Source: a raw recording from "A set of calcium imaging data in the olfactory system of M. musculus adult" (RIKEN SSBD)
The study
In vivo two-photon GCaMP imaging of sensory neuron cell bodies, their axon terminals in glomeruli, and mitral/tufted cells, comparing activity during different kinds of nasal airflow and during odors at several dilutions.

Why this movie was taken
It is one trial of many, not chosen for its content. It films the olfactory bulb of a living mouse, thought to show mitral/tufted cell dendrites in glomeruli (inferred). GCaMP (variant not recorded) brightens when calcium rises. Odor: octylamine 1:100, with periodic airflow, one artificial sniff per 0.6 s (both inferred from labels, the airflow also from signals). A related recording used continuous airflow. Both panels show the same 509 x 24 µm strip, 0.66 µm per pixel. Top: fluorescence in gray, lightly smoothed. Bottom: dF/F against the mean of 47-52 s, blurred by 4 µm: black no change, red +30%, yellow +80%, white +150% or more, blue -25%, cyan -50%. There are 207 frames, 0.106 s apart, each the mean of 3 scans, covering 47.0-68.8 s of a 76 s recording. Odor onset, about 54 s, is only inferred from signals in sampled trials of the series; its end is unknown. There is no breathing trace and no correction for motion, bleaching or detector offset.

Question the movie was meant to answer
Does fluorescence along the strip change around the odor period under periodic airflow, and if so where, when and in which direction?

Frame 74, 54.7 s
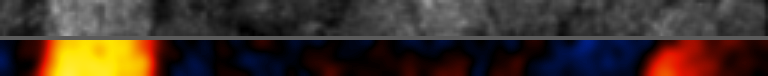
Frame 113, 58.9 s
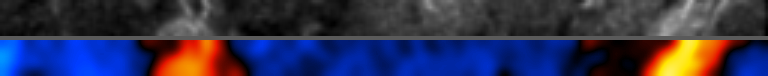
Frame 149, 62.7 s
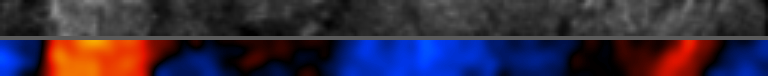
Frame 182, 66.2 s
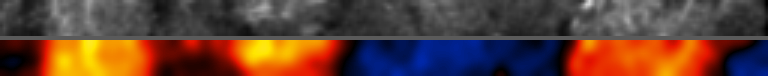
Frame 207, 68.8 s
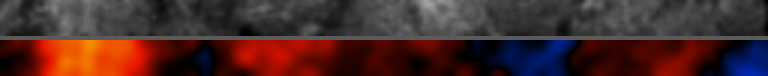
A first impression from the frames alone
One glomerulus fires briefly at odor onset, is suppressed through the odor, then rebounds for seconds. Frames: the territory jumps to about 80% at 54.7 s, is near 30% at 55.0 s and below baseline by 55.7 s. It stays there until 61.3 s, then rises between 61.9 and 63.7 s to about 80% and holds 40-60% to the end. Both positive episodes fill the same outline, so they probably involve the same glomerulus. Unlike its neighbours, the rebound is nearly tonic. Inference: sensory axons may enter depolarisation block and recover as odor thins, or inhibition may cut the response and then release. The slow ramp over several sniffs seems to fit falling odor concentration better than a fast synaptic rebound. The notes say continuous airflow changes the during-odor phase.

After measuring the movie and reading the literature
Glomerulus quiet during odor, active again afterwards
One odor-processing unit in a mouse's brain fires on the first artificial sniff of octylamine, stops firing while the odor lasts and then stays active for at least seven seconds; with steady airflow it instead fires on every odor pulse, yet shows nearly the same late activity.

The cause is untested: there is no odor sensor, dilution series, changed odor duration, inhibitor or sensory-terminal recording. What follows is one glomerulus in four trials of one strip.

Seen. In the main movie a territory about 62 µm wide brightens to about +90% at 54.8 s, 0.14-0.18 s before one strong neighbour in all four trials and about one frame before another, which is clipped. It stops firing within about one sniff, while other glomeruli follow the sniffs until about 60.7 s. It then climbs, half-way by 62.1 s, and stays at roughly +30-50% to the end of the movie. The second periodic trial shows the same. Drift is at most 0.2 px, and scan averaging or blur could not create a 6 s silence or a 7 s plateau. The word 'suppressed' is too strong: tissue that does not respond drops nearly as much. Failure to fire is the secure part.

In 2 of 2 continuous-airflow trials the same glomerulus fires on 10 of 10 odor pulses. It then dips briefly and rises to nearly the same level (gray dF/F 1.45 and 1.40, against 1.62 and 1.39), with half-rise 0.3-0.5 s earlier. So the late phase does not need a silent odor period, and rebound from that silence is unlikely.

Inferred, about 0.5. The glomerulus is sensitive to octylamine: active when odor is low, held down when it is high and poorly cleared. Leading the onset, returning slowly as odor presumably wanes and returning sooner under steady flow fit. Several measurements do not. No second burst appears on the falling side of continuous pulses. A neighbour becomes active late without a clear onset burst. The earlier return under steady flow starts from a shallower dip. The reader's slow-ramp argument for falling odor is therefore partly supported. Its proposed site, sensory axon block, is not shown; it would have to clear between continuous pulses, or the dose there must be lower. Inhibition is equally possible.

The nearest paper opened, PMC8059884, reports strong adaptation at high concentration, including in a most sensitive glomerulus. PMC11908152 reports non-monotonic concentration curves, and PMC3578271 OFF cells. What is left is the separation in one glomerulus: airflow mode changes the during-odor phase but hardly the after-odor phase. Odor dose and trial order may differ between airflow modes. The source paper could not be read, and the file label suggests these trials are in its Figure 8 or S8. A dilution series and varied odor duration, with sensory terminals imaged, would decide it.

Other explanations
1. Rebound from sustained suppression, about 0.1. For: dip then overshoot. Against: similar late plateau in 2/2 trials where G1 fired throughout; suppression itself is weak. Release from the short dip after the last pulse, present in 4/4, is not excluded.
2. Sensory axon depolarization block, about 0.25 as the site. For: fast collapse, slow recovery. Against: G1 fires on 20 of 20 pulses in continuous flow, so block must clear between pulses, or the delivered dose is lower (G2 and G4 are smaller there). Not tested.
3. Inhibition within or between glomeruli, about 0.4 as the site. For: G1 collapses as G4 and G6 peak. Against: G4 and G6 respond strongly in continuous trials while G1 keeps firing. Not tested.
4. Circuit or central OFF response, about 0.2. For: OFF cells are in print. Against: lasts at least 7 s, slow ramp. Not tested.
5. Lower odor dose under continuous flow explains the airflow contrast with no airflow effect as such, about 0.4; compatible with the best explanation.
6. Motion, focus, bleaching or display, under 0.02.
7. Trial order, about 0.1: continuous trials carry numbers 9-10, periodic 11-12. The undiminished late response argues against fatigue.

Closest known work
Passages found by keyword were read, not whole papers.
Nearest: PMC8059884 (opened). Glutamate onto mitral/tufted dendrites: higher concentration turns sustained sniff-locked signals into strongly adapting ones, as in the most sensitive glomerulus of one example; excitatory-then-suppressed responses in 3.5% (26/748) of pairs. Same: brief onset then decline. Left as new: the late tonic return in the same glomerulus, and the firing on every pulse under continuous airflow with that return nearly unchanged.
PMC11908152 (opened): nearly half of mitral/tufted glomeruli have increasing-then-decreasing concentration curves. Differs: authors say the drop is not rapid adaptation; no after-response in passages read.
PMC3578271 (opened): OFF juxtaglomerular cells whose latency follows odor duration. Differs: transient, single cells.
PMC6397952 (opened): M/T units reporting concentration increase or decrease. Differs: sniff timescale.
PMC3027679 (opened): continuous clean airflow gives no bulb rhythm in rats. Same: no 0.6 s rhythm before odor under continuous flow.
PMC3610170 (opened): apparent offset responses can come from sniff bursts.
PMC4672005 (opened): cites strong receptor-neuron adaptation at high concentration.

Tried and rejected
Motion, saturation, drift: no explanation. Processing: each frame averages 3 scans and the color panel is blurred by 4 µm, which can soften edges and hide events under 0.1 s but cannot create a one-sniff burst, a 6 s silence or a 7 s plateau; all appear in the less processed gray panel too. Normalising to 47-52 s and the unsubtracted offset can change the size of the dip, so I narrowed that claim. The excerpt ends at 68.8 s, so the end of the late activity is not seen. The 24 µm strip is a slice, so other parts of the glomerulus are unseen. Rebound that needs prior silence: rejected. Second burst on the falling side of pulses: looked for, not found, which counts against my reading. Lead over G6: narrowed after a check. Identical dendrites or axons in both episodes: not shown, inside-G1 correlation 0.38-0.61. Literature on block and afterimage: no direct match.

